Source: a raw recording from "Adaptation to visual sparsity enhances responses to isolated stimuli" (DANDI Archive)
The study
The authors image genetically targeted neurons of the motion-vision pathways in the optic lobe of living, head-fixed Drosophila viewing light and dark patterns. They ask how these cells adapt to stimulus sparsity, that is, whether contrast changes are rare and isolated or dense.

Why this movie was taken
It is one recording of many, across cell types and flies, made to compare visual responses; it was not chosen for what it shows and may be uneventful. Mi1 neurons (ON-pathway medulla cells) of a 2-7-day-old female (UAS-GCaMP6f; R19F01) express GCaMP6f, brighter when calcium rises. One optic-lobe plane. Top: fluorescence. Bottom: change from each pixel's clip median (grey none, white brighter, black dimmer). First minute of 8 min: 195 frames, 0 to 59.69 s, each averaging 4 raw frames, at the stated 13 frames/s (the file also gives a conflicting 3). Stimulus identity and timing, spatial scale and orientation are not recorded. Background was subtracted and the image smoothed; motion and bleaching were not further corrected. Averaging hides fast changes. Speckle is photon noise, paired black and white edges may be motion, and faint stripes may be stray stimulus light.

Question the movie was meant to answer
Does calcium in Mi1 neurons change during visual stimulation, and if so, when and where in the imaged plane?

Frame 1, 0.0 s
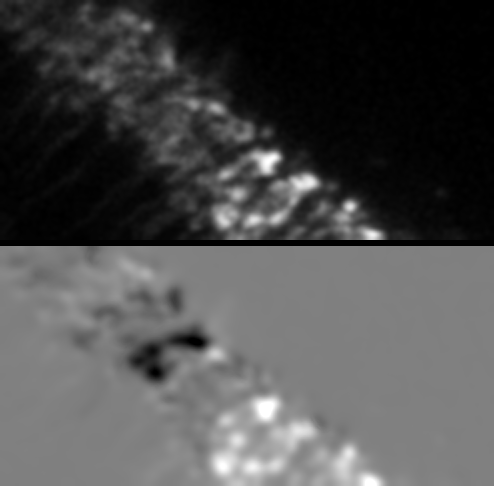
Mi1 neurons carry the brightening (ON) signal through the fly's medulla, one cell per column, so neighbouring columns report neighbouring points in visual space. In other work, photoreceptors drive the lamina neuron L1, which releases glutamate that inhibits Mi1 (PMC6845231). Light reduces that release, so Mi1 depolarizes, calcium enters, and its cholinergic terminals help drive direction-selective T4 cells (PMC5435463). GCaMP6f follows the calcium part of this chain, and the study asks how the response depends on whether contrast changes are rare or dense.

The oblique band is probably a row of Mi1 arbors within one medulla layer, with faint parallel neurites running off one side; the layer cannot be identified here. Calcium is already uneven across the columns. At one end, a group of knobbly, partly ring-shaped arbors is bright and well above its own median, so these cells are probably active, perhaps because their part of the visual field is or was recently brighter. Farther along the band, a compact patch sits well below its median, meaning those arbors spend much of the minute with a higher signal; the rest lies nearer its typical level. Uneven reporter expression alone could shape raw brightness but not these departures from each pixel's median, unless the tissue also lies slightly displaced from its usual position. Without stimulus timing, the cause remains open.

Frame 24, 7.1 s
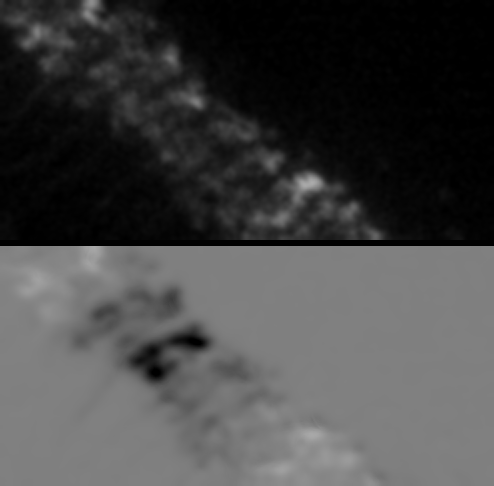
Mi1 calcium changes in three ways here: some columns flare on their own, most of the row then rises together, and the whole row falls. The arbors at the initially active end peak at about 0.6 s and fade over the next two seconds, while quieter columns at the opposite end brighten. A ring-shaped arbor in the active group climbs from about 3 s to a peak at 4.0 s. Such local signals fit separate columns depolarizing as light increments reach their own points in visual space, then calcium being cleared.

At 4.0–4.3 s nearly every column joins in, most gaining about 25–65% within two averaged frames, neurites brightening too. No clear order along the row is resolved, as expected from a widespread light increment. By 5.8 s most of the row has fallen to about half its level before that rise, and it stays low. Probably a widespread light decrement let L1 release more glutamate and hyperpolarize Mi1, closing calcium channels. The arbor pattern is still recognizable at 5.8 s, favouring a calcium fall, but softer detail at 7.1 s leaves some focal shift possible. The dark patch stays below its median even during the shared rise, so later activation or tissue displacement could explain it.

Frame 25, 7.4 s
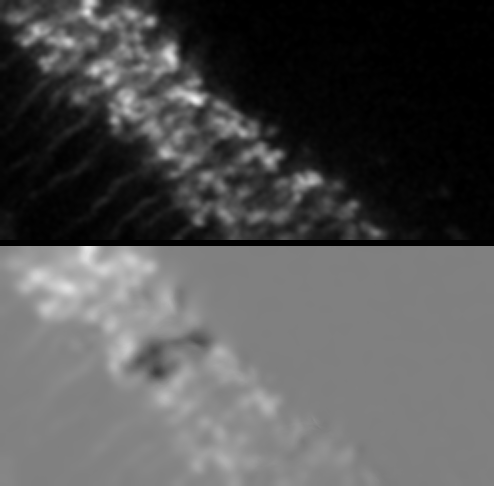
Mi1 calcium rises steeply along most of the row within one averaged frame (0.3 s), ending the low period that began around 5 s, but the response is graded. Columns from the end opposite the initially active group through the middle reach about two to three times their level at 7.1 s, and the gain shrinks toward the initially active end. The thin neurites brighten too, so the signal involves processes as well as arbors. The likely cause is a light increment over much of the visual field sampled here: L1 releases less glutamate, many Mi1 cells are freed from inhibition and depolarize, and calcium enters through voltage-gated channels.

The outer columns of the initially active end hold steady or dim slightly. They may be seeing a different part of the stimulus, or a moving edge may not have reached them yet; one frame cannot show which. The arbors reappear nearly in the same places, but sharper detail and a small shift mean that returning position or focus could add slightly to the rise. The dark patch recovers partly but stays below its median, so its higher-signal period still lies elsewhere in the minute.

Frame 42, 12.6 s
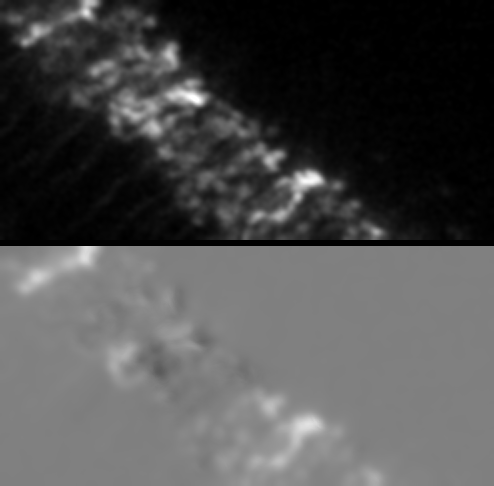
The Mi1 rise completes a run along the row toward the initially active end, and separate, column-like signals then follow. The far columns were near their peak at 7.4 s, whereas the middle columns nearest the initially active end and the ring-shaped arbor peak at 7.7 s, so a light edge crossing visual space fits better than a single flash. The gain is mostly gone by 8.6 s, neurites included, as drive wanes or adapts and calcium is cleared. Blur at 9.2–9.5 s is probably brief tissue motion or defocus.

One narrow strip crossing the band near the end opposite the initially active group stays well above its median and strengthens by 10 s as its neighbours fall. At the initially active end, the ring-shaped arbor, seen here as a knob with a curved branch, climbs from about 11 s and is bright at 12.3–12.6 s. Both structures lie across the row, parallel to the neurites, as expected if each is one Mi1 cell's arbor in one column. Local light at each point probably sets this timing, with the strip seeing lasting or repeated brightening. The dark patch climbs from about 9.5 s to near its median, suggesting that its columns are gaining calcium, although slow tissue drift contributes.

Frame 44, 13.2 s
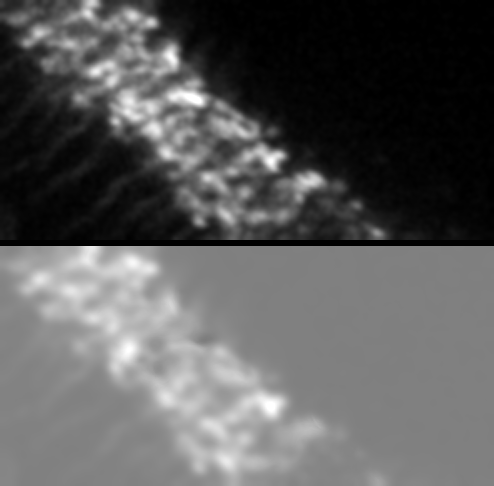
Mi1 activity sweeps along the row of columns, starting from the initially active end, so the arbor and curved branch that brightened at 12.6 s were probably the leading part of this response, not a separate flare. By 12.9 s they are fading while the next columns and the middle of the row rise steeply, but the opposite end is still near its earlier level, apart from its bright strip. By 13.2 s that end has risen too, and many of the columns that peaked at 12.9 s are already declining. The thin neurites brighten in roughly the same order. This is the reverse of the order at 7.4–7.7 s.

A light edge or bar crossing neighbouring points in visual space would release columns from L1 inhibition in turn and fits this order. The reversal makes fixed differences in response delay after a flash an unlikely explanation. Arbors stay in place, so tissue motion is an unlikely cause. The columns beyond the curved branch gain little, and small spots mid-row stay near or below their median, so the response is uneven.

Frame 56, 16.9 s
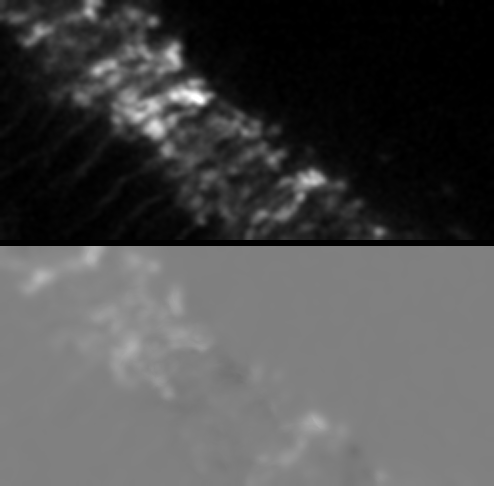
The Mi1 population recovers from the sweep, and most columns lose calcium quickly and then settle. The largest fall comes by 13.8 s, a slower decline continues to about 15 s, and little changes after that. The thin neurites fade with the arbors. Drive from the light increment has probably ended or adapted, letting voltage-gated channels close while pumps and exchangers clear calcium; GCaMP6f's own decay may contribute to the tail.

Recovery is uneven. Middle columns return to their median or slightly below, whereas the strip at the end opposite the curved-branch arbor, the columns of the former dark patch and those just beside it, and the arbor with the curved branch remain above theirs through 16.9 s. Their calcium therefore outlasts the shared response, perhaps because local light persists or these cells adapt less. No second row-wide rise appears.

Paired light and dark edges around mid-row arbors from 13.8 to 15.7 s suggest slight tissue displacement, so those fine contrasts, and possibly the low mid-row spots at 13.2 s, are not secure calcium differences.

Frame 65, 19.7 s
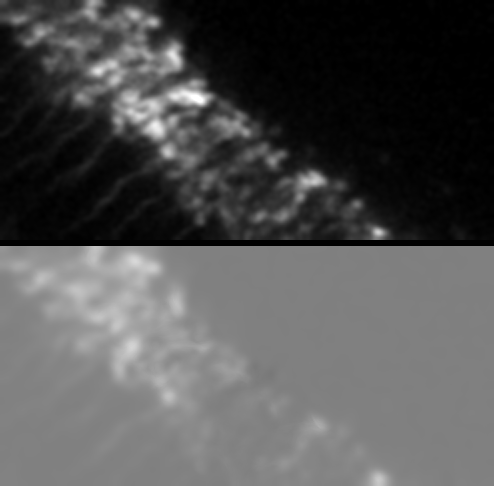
Mi1 calcium rises again by 19.7 s, but this time mainly in columns at the end opposite the curved-branch arbor. Until 19.1 s the row stays near its recovered level, and the bright strip at that end slowly loses much of its excess, so its prolonged signal does eventually decline. Within the next 0.6 s the whole group around the strip brightens, along with the thin neurites beside it. The gain tapers toward the middle of the row, while the arbor with the curved branch dims slightly. One small arbor at the far end, beyond the curved branch, also brightens sharply.

A light increment covering mainly the first group's part of visual space, releasing those cells from L1 inhibition, would explain this pattern. It could also be the start of a sweep entering from the opposite end to the one at 12.6 s, but one frame cannot show direction. Paired edges at 18.5 and 19.1 s suggest slight tissue movement; the broad rise, with arbors in place, is unlikely to be motion alone.

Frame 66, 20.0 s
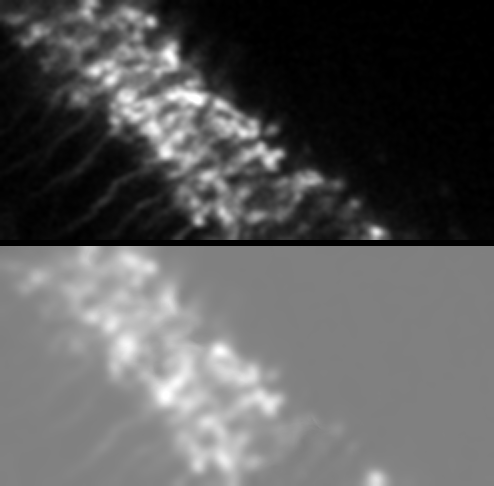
The Mi1 response is travelling along the row: within 0.3 s the middle columns gain calcium steeply, while the outermost columns of the end that rose at 19.7 s hold or begin to fade. This supports a sweep entering from that end, opposite in order to the one at 12.6–13.2 s. Neurites beside the middle columns brighten too, while the arbor with the curved branch has not risen and is slightly dimmer, so the front apparently lies just short of it.

A light edge or bar moving the other way across visual space would release successive columns from L1 inhibition in this order, though a flash with different response delays remains possible. The small far-end arbor stays bright ahead of the front, so it probably has a separate local drive. The arbors shift slightly together, making fine edges in the change map unreliable, but this cannot explain whole middle arbors brightening while others fade.

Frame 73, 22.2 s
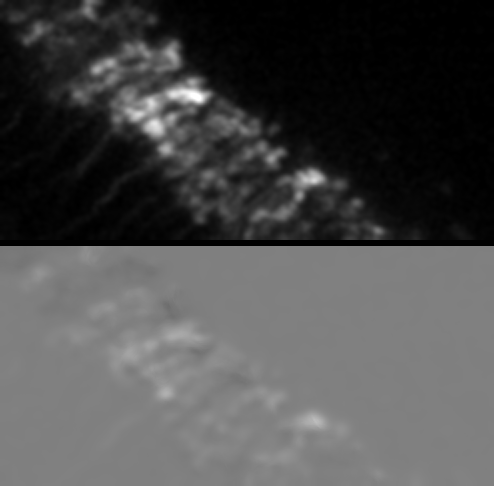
The Mi1 response completes its run along the row, and calcium then falls in the order in which it rose. The end where the sweep began drops first. The middle columns peak near 20.3 s and lose most of their gain by 21.5 s, while the arbor with the curved branch, still unresponsive at 20.0 s, climbs until about 20.6–20.9 s. This late rise strengthens the case for a sweep opposite to the earlier one, as a light edge or bar moving back would produce; unequal delays after a flash now fit less well, because the order reversed. The small far-end arbor fades before the front could reach it, supporting a separate drive.

By 22.2 s most columns and neurites are near their median, probably as L1 inhibition returns or the drive adapts and calcium is cleared. The curved-branch arbor stays raised, as after the first sweep, and so do the columns of the former dark patch, which now form the brightest strip across the row. The earlier persistent strip near the opposite end has returned almost to its median, so its lasting signal was temporary. Local light, or slower adaptation and clearance in particular cells, could set these differences.

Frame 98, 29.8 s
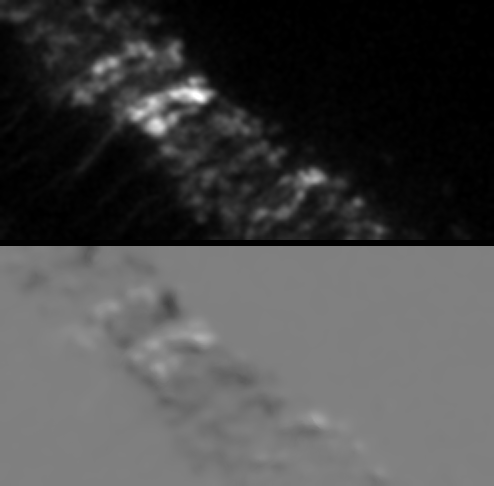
Mi1 neurons give another shared calcium response, this time running from the curved-branch end, and then fall below the level left by the previous one. Calcium drifts down until 24.9 s. At 25.2 s it rises first in columns beside the curved-branch arbor, including a process leaving the band; most of the row follows by 25.5 s, neurites included, and the outermost columns of the opposite end peak last, at 25.8 s. The curved-branch arbor itself gains little. The order matches that at 13 s and reverses that at 20 s, as a light edge or bar moving back would produce. Shared rises near 7, 13, 20 and 25 s, each opposite in order to the last, suggest a recurring moving light increment that relieves L1 inhibition, though the stimulus timing is unknown.

By 27.4 s most of the gain is gone, and by 28.6 s many middle columns are below their median, with only slight recovery by 29.8 s. A light decrement restoring L1 inhibition, or adaptation, could lower calcium this far; paired edges mean some small dark spots may be displacement.

The strip formed by the former dark patch stays bright as its neighbours dim. One neurite leading toward it also remains visible while others fade, so it probably belongs to the same persistently active cell.

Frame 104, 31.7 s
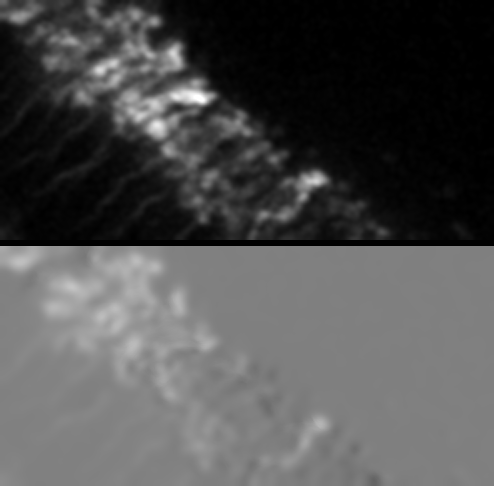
Mi1 neurons begin another shared calcium response after almost two seconds at a low level. Until 31.4 s most columns change little, and the bright strip holds its high signal. By 31.7 s, one averaged frame later, calcium is up steeply across the end opposite the curved-branch arbor, most strongly in its outer columns, and the gain tapers through the middle. Several neurites light up beside the arbors, so the rise again includes the cells' thin processes. Release from L1 inhibition by a light increment is the likely cause. Rises spaced about 6 s apart strengthen the case for a repeating stimulus.

The gradient resembles the start of the sweep at 19.7 s, but one frame cannot show direction. The curved-branch arbor now brightens too, unlike then, so a simple front from one end does not explain everything; local light or a flash could contribute. Paired edges at 31.4 s suggest slight displacement, which may add to its gain but is unlikely to explain the broad, graded rise.

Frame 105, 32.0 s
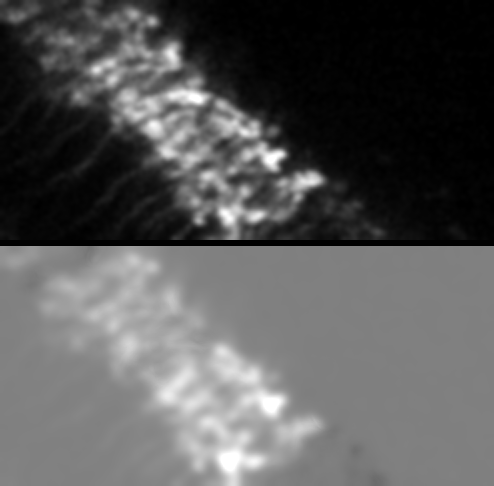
Mi1 activity moves along the row again, from the end opposite the curved-branch arbor toward that arbor. Middle columns that had risen only a little at 31.7 s gain calcium steeply within one averaged frame, while the outermost columns of the leading end already dim and their neurites fade slightly. This repeats the order at 19.7–20.0 s, as expected if a light edge or bar crosses visual space and releases successive columns from L1 inhibition; fixed delays after a flash would not also give the reverse order seen at 13 and 25 s.

The strongest gains are two compact spots on opposite edges of the band, just before the curved-branch arbor. The one on the neurite side continues into a bright process leaving the band, so calcium probably rises in an arbor and its attached neurite together. The curved-branch arbor, already brighter at 31.7 s, gains further along with these neighbours, so at least part of its rise belongs to the shared response, although its early start could reflect added local light. Columns beyond it stay near or below their median. Arbors shift slightly together, too little to explain whole columns brightening.

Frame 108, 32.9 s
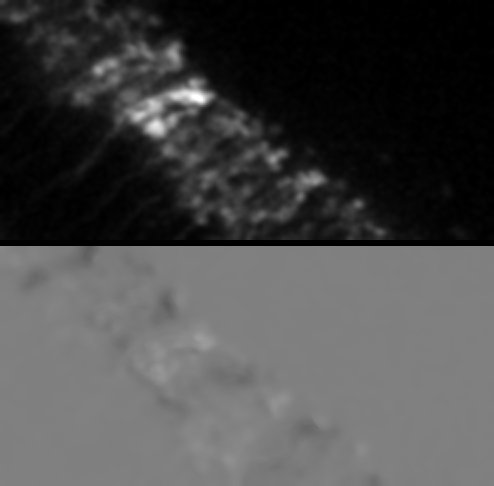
Most Mi1 columns lose calcium soon after the sweep passes, dropping steeply within 0.3 s and returning to about their median by 32.9 s. The compact spot on the neurite side and its attached process fade together, as expected if they belong to one cell. The curved-branch arbor and the spot on the opposite edge hold their signal longer, to about 32.3 s, before falling, which again fits a response ending later farther along the row. The trailing edge of a light bar would restore L1 inhibition, close calcium channels and let pumps clear calcium. Rapid adaptation could do the same, and GCaMP6f's own decay limits how fast the fall can look.

The strip took part in the sweep, with a gain about half that of the middle columns, and now settles back to its high level rather than to that of its neighbours. The neurite leading to it stays visible, so these processes probably keep high calcium between sweeps. Beyond the curved branch, small arbors brighten slightly, perhaps as a late, weak response, but paired edges leave displacement possible.

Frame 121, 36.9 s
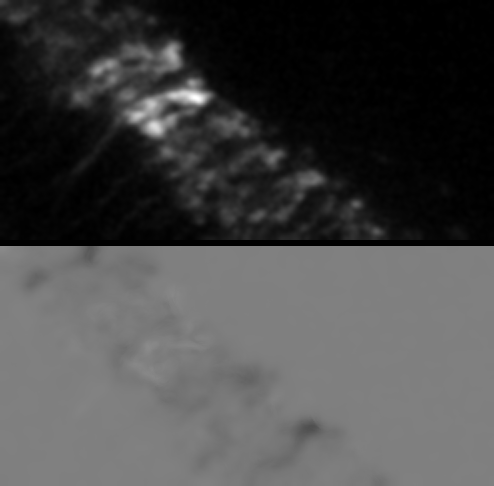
Mi1 neurons enter a quiet period of over three seconds with no new shared response. Most of the remaining fall is over by about 33.5 s, and the row then stays nearly flat to 36.9 s, with middle columns slightly below their median and most thin neurites faint. With no fresh light increment, L1 inhibition has probably returned or the drive has adapted, and calcium entry and clearance have come into balance. The next rise, if the roughly 6 s spacing holds, would not be due until about 37–38 s, so this gap fits a repeating stimulus.

The strip's signal changes little, and it and the neurite leading to it remain prominent. The curved-branch arbor drops clearly below its median by 33.5 s and stays there, unlike after the 13 and 20 s sweeps, so its lingering calcium is not a fixed property of that cell; local light or adaptation may set it. Paired edges around 33.5 s suggest slight displacement, which could exaggerate some fine contrasts.

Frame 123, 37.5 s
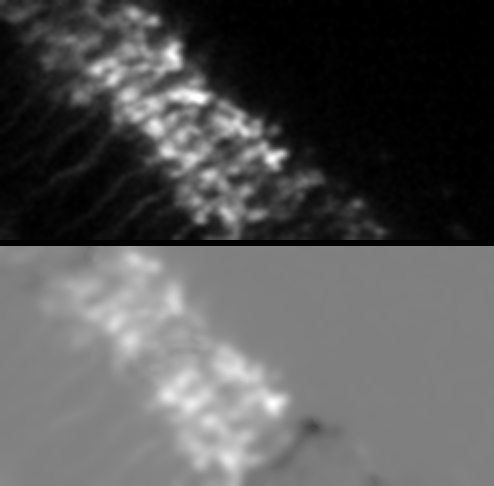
Mi1 neurons end the quiet period with another travelling response, this time running away from the curved-branch arbor toward the opposite end, the reverse of the one at 32 s. At 37.2 s calcium jumps first in the middle columns beside the curved-branch arbor, strongest in the same two compact spots on opposite band edges and the attached process. By 37.5 s those spots are fading, while the columns on both sides of the strip rise steeply and their neurites light up. A light edge or bar moving the other way, relieving L1 inhibition column by column, fits this order. Onset about 5.5 s after the last response supports a repeating stimulus of alternating direction.

The curved-branch arbor stays below its median, although it led the similar sweep at 12.6 s, so its cell's drive or responsiveness has changed, or the stimulus started short of it. The strip gains only modestly; its calcium or the indicator may be near a ceiling. Slight displacement shows at 37.2 s but cannot explain this ordered rise.

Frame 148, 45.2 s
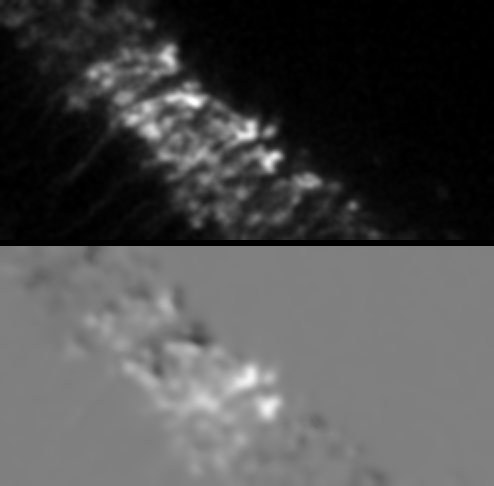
Mi1 calcium clears after the sweep, then returns in another response starting at the end opposite the curved-branch arbor. By 38.8 s most columns and neurites have lost most of their gain and are near their median, and they decline only slowly until 42.8 s, as expected if L1 inhibition has returned or the drive has adapted. The curved-branch arbor stays mostly below its median, apart from a small, late rise peaking at 38.8 s.

By 43.7 s the outermost columns of the opposite end begin to rise, and by 44.0 s they are strongly up, with their neurites, while the gain tapers toward the middle. The middle columns peak at 44.3–44.6 s. By 45.2 s the outermost columns have fallen to their median or slightly below, while the middle columns remain raised, most strongly in knobbly spots on the edge away from the neurites. This order resembles the sweeps at 20 and 32 s, and the roughly 6 s spacing holds, so a light edge or bar probably crossed in that direction again.

Paired edges at 45.2 s suggest displacement, which may exaggerate the edge spots but not explain the earlier broad, graded rise.

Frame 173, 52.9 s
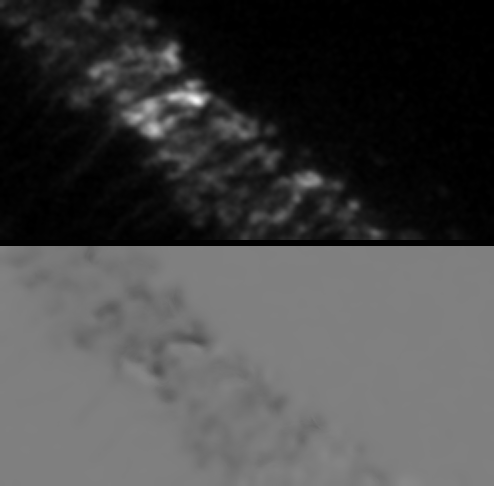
Mi1 calcium clears after the sweep, then returns in a weaker sweep running the other way, and finally flares locally at the curved-branch end. Middle columns lose most of their gain by about 47 s and lie near or below their median by 49.2 s. At 49.5 s calcium rises first in the columns beside the curved-branch arbor, which itself joins in; by 49.8 s most of the row and its neurites are up, and by 50.2 s the middle is falling while the outermost columns of the opposite end peak. A light edge or bar relieving L1 inhibition in that order fits, as near 25 and 37 s, and onset about 6 s after the last response keeps the rhythm. Most of the gain is gone by 50.8 s.

The curved-branch arbor then flares again along its length at 51.4–51.7 s, and small arbors beyond it brighten while the middle stays below its median. No sweep accompanies this, so a local light increment is more likely. The flare shows that the cell had not lost its responsiveness, so its weak response near 37 s more likely reflected local drive or temporary adaptation.

By 52.9 s most columns and neurites are at or below their median, probably through renewed L1 inhibition or adaptation. The strip stays bright but has dipped below its median; paired edges and blur around 48–49 s leave slight displacement possible.

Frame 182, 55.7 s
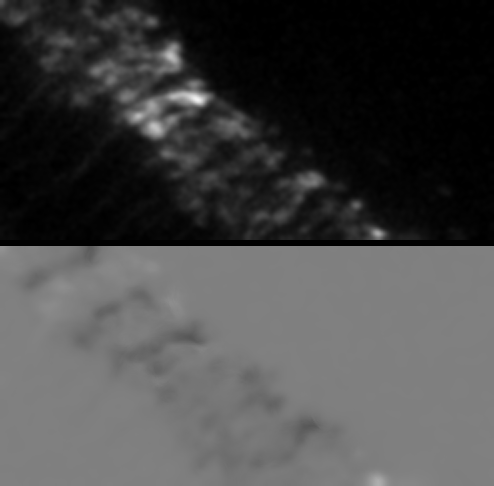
Mi1 neurons stay in a low-calcium period for about 2 s, then begin a weak response at both ends of the row. Until 54.8 s most columns change little and stay near or below their median, as expected while L1 inhibition persists or the drive is adapted. By 55.1–55.4 s arbors in the outer columns of the end opposite the curved-branch arbor start to brighten, and by 55.7 s the small arbor at the far end, beyond the curved branch, flares sharply. The middle columns and curved-branch arbor instead dim further.

The same far-end arbor flared at 19.7 s as a response began at the opposite end. This suggests that two separate points in visual space receive light increments at nearly the same time, perhaps from two edges of one pattern. Onset about 6 s after the sweep that began at 49.5 s fits the recurring stimulus, but no new sweep has yet developed. The strip stays bright. Paired edges suggest slight displacement, which could add to the modest rise but hardly to the compact far-end flare.

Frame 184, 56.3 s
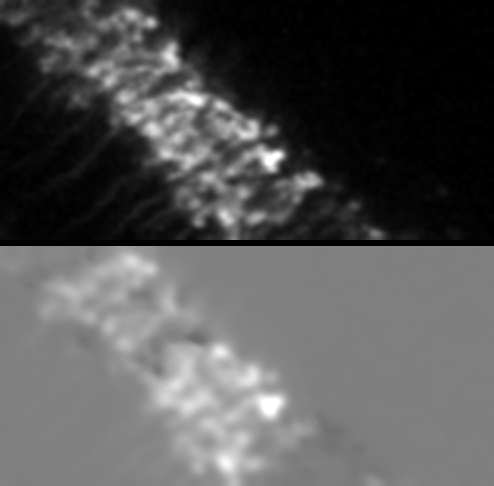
The weak rise at 55.7 s was the start of another sweep along the row of Mi1 columns, from the end opposite the curved-branch arbor toward that arbor. By 56.0 s calcium jumps across the leading end, neurites included, and tapers through the middle while the curved-branch arbor is still below its median. By 56.3 s the outermost columns and their neurites are fading, the middle columns are near their brightest, and the curved-branch arbor has risen slightly above its median. A light edge or bar relieving L1 inhibition column by column fits this order, seen before at 20, 32 and 44 s.

The strongest gains are the same two compact spots on opposite band edges as at 32.0 s, one again continuing into a process leaving the band, so these cells respond strongly and repeatably. The small far-end arbor fades before the front arrives, again suggesting separate drive. The strip gains little. Slight displacement may explain the dark edges beside it, but not the ordered rise.

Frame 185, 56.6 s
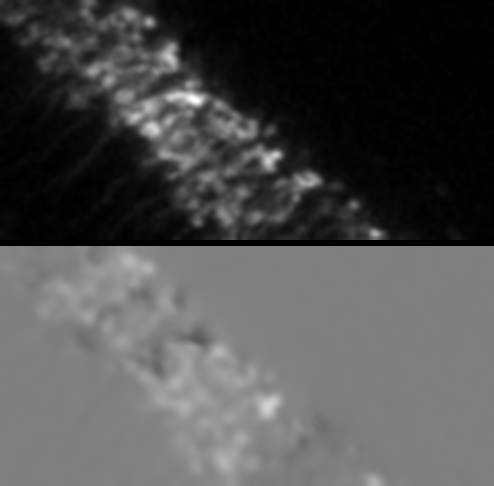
Mi1 calcium falls across most of the row within one averaged frame (0.3 s), so the sweep's response is already ending. The loss is steep in the middle columns, including both compact spots and the process attached to the neurite-side one, and the thin neurites fade as well. Most arbors still sit slightly above their median. Renewed L1 inhibition behind a light edge or bar, or fast adaptation, would close calcium channels while pumps clear calcium, as after 32 s.

The curved-branch arbor changes less than its neighbours, consistent with a later response farther along the row. Beyond it, a small far-end arbor brightens as the middle dims. This could be the front arriving there, so the earlier inference that far-end activity is driven separately is less secure; local light remains possible.

The strip again keeps its high signal. Paired edges beside it suggest slight displacement, which cannot explain the broad fall with arbors still sharp and in place.

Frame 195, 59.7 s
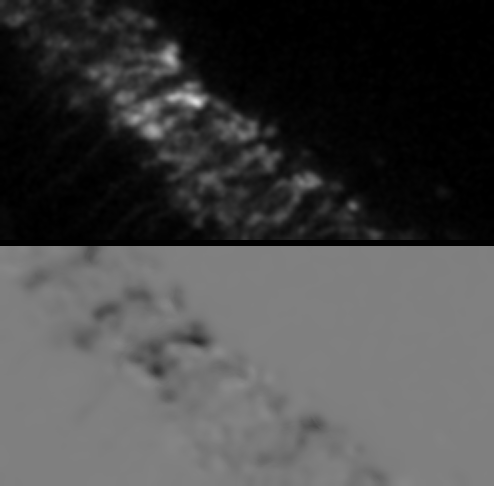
Mi1 neurons finish the sweep and settle into another low-calcium period. Most columns and thin neurites are near their median by 57.2 s and change little afterward, as expected if L1 inhibition has returned or the drive has adapted and calcium has been cleared. The small far-end arbor stays bright until at least 57.5 s and has faded by 58.2 s, so it outlasts the middle columns. This late response fits the front reaching the last columns in the row, though its own local light remains possible. The curved-branch arbor falls clearly below its median by 57.5 s and stays there.

The strip remains the brightest structure, but by 59.7 s parts of it are below their median and the neurite leading to it is fainter. Its excess has shrunk over the last quarter of the minute, so slow adaptation, fading light or bleaching could contribute; paired edges make small displacement likely too.

Over this minute, then, Mi1 calcium changes repeatedly. From 7 s on, responses come every 5.5–7 s and travel along the row in one direction and then the other, on top of local differences that change more slowly.

